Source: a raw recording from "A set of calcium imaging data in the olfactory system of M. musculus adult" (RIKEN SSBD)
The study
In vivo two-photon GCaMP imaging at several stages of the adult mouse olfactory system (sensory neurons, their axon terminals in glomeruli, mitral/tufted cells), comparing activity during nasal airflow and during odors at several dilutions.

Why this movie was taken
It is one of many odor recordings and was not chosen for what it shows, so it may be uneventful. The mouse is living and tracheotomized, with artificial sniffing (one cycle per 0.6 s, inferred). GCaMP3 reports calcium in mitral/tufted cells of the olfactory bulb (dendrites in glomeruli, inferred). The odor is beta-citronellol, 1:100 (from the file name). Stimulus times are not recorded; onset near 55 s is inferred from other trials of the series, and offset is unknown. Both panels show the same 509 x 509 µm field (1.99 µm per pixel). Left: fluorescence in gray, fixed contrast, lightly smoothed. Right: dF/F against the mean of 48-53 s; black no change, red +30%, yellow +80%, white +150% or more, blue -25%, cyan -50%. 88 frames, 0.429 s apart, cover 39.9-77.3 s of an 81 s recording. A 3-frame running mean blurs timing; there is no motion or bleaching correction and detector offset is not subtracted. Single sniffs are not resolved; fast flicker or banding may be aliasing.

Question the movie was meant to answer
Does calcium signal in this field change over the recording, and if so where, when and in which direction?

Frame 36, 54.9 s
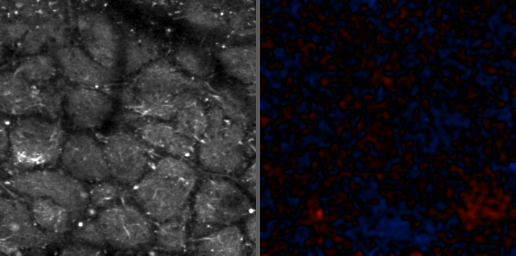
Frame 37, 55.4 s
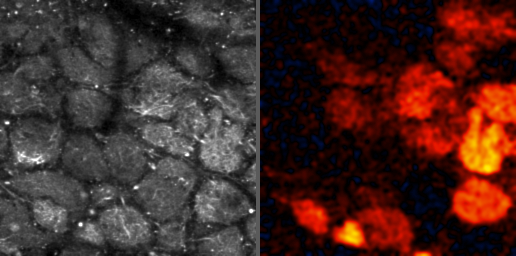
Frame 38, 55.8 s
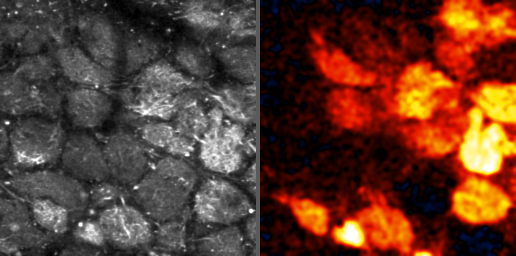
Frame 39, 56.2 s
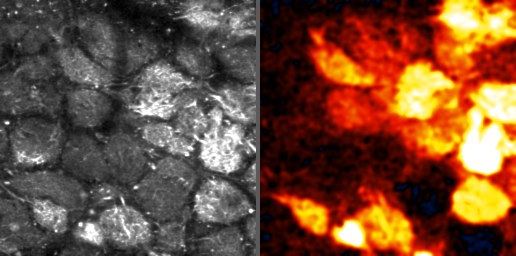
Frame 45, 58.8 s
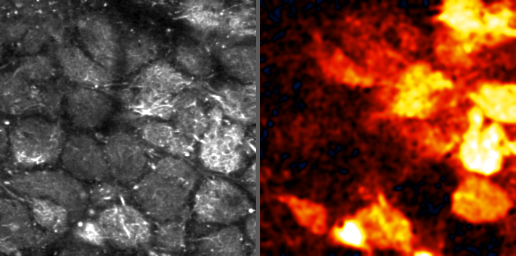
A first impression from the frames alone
One glomerulus responds only at odor onset. Seen: it joins the common onset, reaches about +33%, and drops to +13% by 57.1 s and +8% by 57.9 s, while the elongated glomerulus above and the central one stay strongly raised. Notes report the same in repeats. Inference: rapid receptor-neuron adaptation, strong feedback, or inhibition from later-recruited neighbours converts sustained odor into an onset signal.

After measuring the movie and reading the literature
One glomerulus fires only when odor begins
In one mouse given a rose-citrus odor for about 12 seconds, one of 14 measured responding regions of the olfactory bulb lit up only for about the first second, in all three recordings, while the others stayed active; brief onset responses of this kind are already described, and the cause here is untested.

In 3 of 3 trials of one field in one mouse, 1 of 14 measured responding regions answered only the start of the odor. The tests that would give the cause (sensory terminals, dilutions, blank valve, GABA block) could not be run.

Most driven glomeruli stay active until about 67 s. The round glomerulus left of centre rises with them to +54% and loses most of that within three frames. The first reader's +33% underestimates the peak; the description holds. The peak is 26-45 times pre-odor noise, movement is below half a pixel, and no core pixel is saturated. Its late/peak ratio is 0.11-0.18, against 0.42-0.88 in the other 13 regions. A pixel map shows one dark disc containing 82-96% of strongly transient pixels. One further weak blob appears in the main movie only.

The late +10% matches a sustained glow in the dim tissue around it. With that subtracted the glomerulus sits near baseline; whether slightly above or below depends on the fraction subtracted, so suppression is not shown. The 3-frame running mean widens the event but cannot make it, because a sustained step stays flat. Nor can projection, as each image is a single plane scan. The true duration is about a second or less; fits range from 0.03 to 0.80 s with the indicator decay assumed.

The mechanism is inference. I favour loss of excitatory input through rapid sensory adaptation or falling release, about 50%. Glutamate imaging on mitral/tufted dendrites found repeatable, glomerulus-specific onset transients, more adaptation at high concentration, and matching calcium (PMC8059884). Against it, output adapts more than input across repeated pulses (PMC8474650), and the fall coincides with near-maximal neighbouring activity, so bulbar inhibition stays at about 27%. A delivery overshoot, about 15%, is weakened by weaker glomeruli that persist and by poor threshold fits, but the argument that this glomerulus falls while the elongated one still rises holds in only 1 of 3 trials. A valve-pressure response has no offset counterpart but lacks a blank.

The record has no paper text, and the source was not found; its Figure S4 may plot this recording. Since onset-only glomeruli are already in print, what is left is one clean, repeated, unusually complete example. Imaging this glomerulus's terminals over a dilution series, with a blank valve, would decide: a brief terminal signal places the cause at the input, a sustained one in the bulb.

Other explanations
(1) Bulbar inhibition, feedback or from later-recruited glomeruli, about 27%. For: the drop (frames 40-41) comes when neighbours are at or near maximum; the top glomerulus half-rises 0.9-1.2 frames later. Against: no proven suppression below baseline; at 0.43 s with a 3-frame mean this is correlation only. Missing test: terminal imaging or GABA block.
(2) Delivery overshoot reaching threshold only in an insensitive glomerulus, about 15%. For: all regions decline from a peak. Against: a static threshold on each of ten other regions fits worse than a brief pulse over the same frames (best threshold rms 5.4/5.1/7.6%; best pulse 1.4/1.7/1.0%, a check, though the pulse has more free timing parameters); weaker glomeruli persist (top 0.58-0.71, far-left 0.82-0.96). The order argument (this one falling while the elongated one still rises) holds in the main movie only, 1 of 3. Not excluded, since each receptor has its own kinetics.
(3) Pressure response to the valve, about 5%. No offset burst, but no blank trial.
(4) Scatter or movement as the transient, about 1%; scatter does explain the late residual.
(5) Receptor antagonism or depolarization block: forms of the input cause, not separable here.

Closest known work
PMC8059884 (opened): nearest. Same: transient increases right after odor onset in single glomeruli, others sustained, consistent over repeats; high concentration makes responses highly adapting; M/T calcium follows glutamate. Differs: glutamate sensor, 2-4 s odors, other odors. Left as new here: only one more example, with complete shutdown during a roughly 12 s odor.
PMC4219419 (opened): 15 s odor; tufted cells phasic then weaker tonic, mitral cells mixed. Differs: cell bodies, partial decay.
PMC8474650 (opened): M/T output adapts more than receptor input across repeated pulses. Differs: between-pulse adaptation.
PMC4585128 (opened): habituation after 30 s odor, attributed to reduced peripheral input. Differs: later test pulses, wide field.
PMC11908152 (opened): non-monotonic M/T glomeruli, stated not to be rapid adaptation.
PMC6397952 (opened): M/T spikes signalling concentration change.
PMC3610170 (opened): M/T dynamics in two brain states; no matching case in the passages read.
PMC6666444 (not in the open collection): Lecoq 2009, peripheral adaptation at high concentration; a lead only.

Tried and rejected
Scatter as cause of the transient: rejected by time course and borders (rim ratio 0.57-0.61). Movement, saturation, repeated frames: rejected. Running mean as cause: rejected, since a sustained step stays flat after a 3-frame mean; the mean only widens the event. A true 10% sustained part: rejected as rim light. Suppression below baseline: not shown, its sign depends on the rim fraction. A fixed event duration: dropped, since fits range 0.03-0.80 s. Strict uniqueness: narrowed to 1 of 14 regions because of one weak blob in the main movie. Earlier half-rise than the elongated neighbour (0.6-0.9 frame): not used as latency, because a response cut short reaches half its peak sooner.

